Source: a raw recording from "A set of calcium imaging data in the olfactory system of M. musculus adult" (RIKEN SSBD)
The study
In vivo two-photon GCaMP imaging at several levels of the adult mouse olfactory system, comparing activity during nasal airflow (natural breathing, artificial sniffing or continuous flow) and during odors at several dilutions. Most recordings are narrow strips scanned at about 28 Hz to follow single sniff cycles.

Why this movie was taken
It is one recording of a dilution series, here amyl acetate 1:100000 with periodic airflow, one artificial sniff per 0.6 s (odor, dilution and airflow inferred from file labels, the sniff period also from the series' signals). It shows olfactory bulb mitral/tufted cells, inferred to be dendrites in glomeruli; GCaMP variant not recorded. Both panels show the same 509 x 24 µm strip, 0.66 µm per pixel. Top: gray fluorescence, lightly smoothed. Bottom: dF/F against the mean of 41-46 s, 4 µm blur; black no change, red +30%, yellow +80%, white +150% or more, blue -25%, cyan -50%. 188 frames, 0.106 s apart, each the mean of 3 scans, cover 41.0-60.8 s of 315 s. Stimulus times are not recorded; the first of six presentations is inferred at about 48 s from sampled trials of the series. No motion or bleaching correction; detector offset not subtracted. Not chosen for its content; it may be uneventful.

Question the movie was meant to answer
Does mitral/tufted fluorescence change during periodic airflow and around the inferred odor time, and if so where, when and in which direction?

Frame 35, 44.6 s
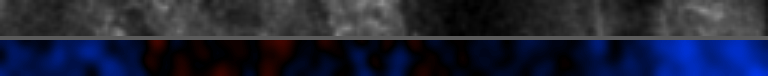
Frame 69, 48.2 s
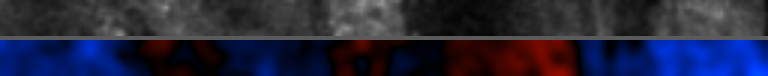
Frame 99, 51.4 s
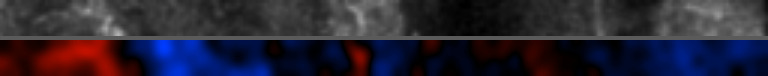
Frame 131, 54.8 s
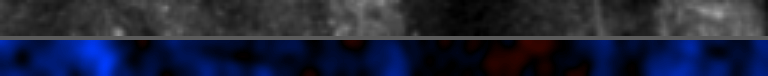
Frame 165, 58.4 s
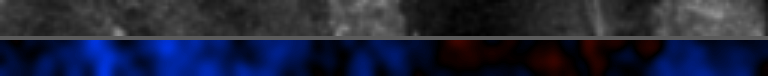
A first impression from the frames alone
One process stays active for about 2 s after its glomerulus has returned to baseline. Seen: the middle patch is near baseline by 50.5 s, yet a narrow branched process stays clearly raised at 50.5, 51.2, 51.4 and 51.7 s (notes: 30-40%). Part of the surrounding neuropil is below its mean at 51.2-51.4 s. The process is not distinct before the odor. It mostly fades around 52 s, but a faint positive band still follows its path at 52.2 and 53.4 s, so its tail may be longer than the notes state. Inference: one mitral or tufted cell keeps firing or keeps admitting calcium while sister dendrites fall silent, for example through a plateau, a longer-lasting input or weaker inhibition. Cells of one glomerulus are known to differ in timing, but an off-lagging single dendrite after a two-sniff stimulus deserves a closer look. A local focus change is less likely because the neighboring dark cell bodies persist.

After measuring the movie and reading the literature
One nerve branch stays on after the smell
In a mouse's smell centre, one thin nerve branch was bright for about two seconds after the cluster around it had finished responding to an odor, but this was seen in only one odor presentation and the same branch also flickered weakly twice without odor.

First, what could not be tested: this file holds one of six odor presentations and no other movie was available, so whether the effect returns with odor is unknown. The count is one process, in one of one presentation.

Mitral and tufted cells of one glomerulus share their sensory input, so a branch that disagrees with its surroundings shows what the individual cell adds. The first reader saw such a branch, and it is there. The middle patch responds to two artificial sniffs, peaking at 49.06 and 49.69 s, and is back at baseline by 50.4 s. A thin branched process then stands 32-37% above its own baseline until 52.0 s, while the rest of the patch is 4-7% below its mean. The process-to-flank ratio is 1.42 in held-out frames; the same mask at 209 other positions gives at most 1.10.

It is not a slow tail. The neuropil-subtracted excess is flat for 1.5 s and then falls, whereas the flank decays with a time constant of 0.19 s. Between the two sniffs there is no excess; it builds from about 50.0 to 50.5 s. "Stays active" may therefore be wrong: a late or offset burst fits equally well. Bright neuropil and display clipping prevent a decision.

Lateral motion does not explain it. A small focus change is not fully excluded: patch structure outside the process dips, mainly at a lower-edge spot that brightens at the same time and may be another branch. Other regions of the strip are no worse than later. Averaging three scans and light smoothing cannot create a two-second branched signal.

A finding the reader missed cuts both ways. The same footprint lights briefly at 42.1-42.8 and 54.6-55.4 s, at about 30% of the amplitude. This points to one active cell, but two of its three episodes are not linked to odor, so coincidence stays at about one in four. Near the thin line on the right, another structure shows a long local rise beginning with the odor.

The biology is known in kind. Under artificial inhalation sister tufted cells differ in timing, and some mitral responses outlast any sensory input (PMC6597857). Mitral cells occasionally show off-responses, tufted cells none in almost 1000 pairs (PMC4219419). What I did not find in print is a single tuft branch with a plateau against its own silent glomerulus. Cell type and mechanism are inferred. The parent paper was not located. The decisive test is the other five presentations.

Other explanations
1. Spontaneous burst that happens to follow the odor (about 25%). For: two weaker episodes with the same footprint at 42.1-42.8 and 54.6-55.4 s. Against: much larger and longer, and close to the odor.
2. Axial focus shift bringing a bright process into plane (about 8%). For: patch structure outside the process falls to r=0.93-0.95 at 50.6-51.8 s, against 0.98 before and 0.96-0.97 after, and a bright spot above falls to 0.93-0.96. Against: the largest changes outside the mask are at one place on the lower edge (rows 9-11, columns 113-115), which brightens at the same time as the process and may be another branch; registration shifts are about 0.1 native pixel or less; left, line and right regions at 50.4-52.1 s are no worse than afterwards and the dark hole does not change.
3. Lateral motion (under 2%). No shift of the baseline image up to 3 native pixels reproduces the footprint; best r=0.23.
4. Slow indicator decay in a brightly labelled branch (about 5%). Against: flat for 1.5 s while the flank decays with tau 0.19 s.
5. Processing: averaging of 3 scans, smoothing, gamma, clipping, repeated frames or bleaching (under 2%). Averaging over 0.1 s and light smoothing cannot create a 2 s branched excess; the process is well below clipping after 50.2 s; no duplicate frames.
6. A non-mitral/tufted process such as an external tufted or other juxtaglomerular cell. Not excluded; labelling is inferred from the record.

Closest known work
Nearest: PMC6597857 (opened): artificial inhalation and two-photon GCaMP6f in mouse bulb. Sister tufted cells of one glomerulus differ in latency, rise time and duration, and some mitral responses outlast any sensory-neuron input, often longer than the 4-s interval between sniffs. It proposes intrinsic prolonged bursts or secondary external tufted excitation. Same: single cells outlasting input. Differs: somata and inhalation-triggered averages. What is left as new: one tuft branch seen against its own silent neuropil after two odor sniffs, once.
PMC4219419 (opened): mitral cells occasionally show off-responses; none detected in almost 1000 tufted cell-odor pairs. Same: post-odor activity. Differs: somata, 15 s odor.
PMC5890244 (opened): sister mitral/tufted cells of the M72 glomerulus show temporally diverse odor responses. Differs: spikes in awake mice, first-sniff analysis.
PMC6397952 (opened): a subset of mitral/tufted cells respond to concentration decrements. Differs: unit recording.
PMC8982644 and PMC4254087 (abstracts only): spontaneous burst firing of mitral cells; supports the coincidence rival.
Carlson et al. 2000 on long-lasting mitral depolarizations: not opened; seen only in the reference list.

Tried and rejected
- Shift test: displacing the baseline image by up to 3 native pixels gives at most r=0.23.
- Focus test: left, line and right regions are no worse than later. Against my reading: patch structure outside the process does dip, mostly at a lower-edge spot that brightens at the same time.
- Same-mask control: no other of 209 positions exceeds 1.10 at 50.7-52 s. Against uniqueness over the whole movie: four adjacent positions near the thin line on the right reach 1.37-1.49 in a window starting at 48.95 s, so another structure has a long local rise that begins with the odor.
- A first strip-wide search for unusual residuals was uninformative: pre-odor maximum 1.39 against 1.43 in the plateau window, and later windows reach 1.63.
- Sniff-locking of the plateau: 0.6-s amplitude 0.036 in the process and 0.059 in the flank over three cycles; nothing concluded.
- Amplitude at the odor peaks was not compared because part of the display clips.
- The window z values of a check (about 13-16) treat frames as independent and are not relied on.

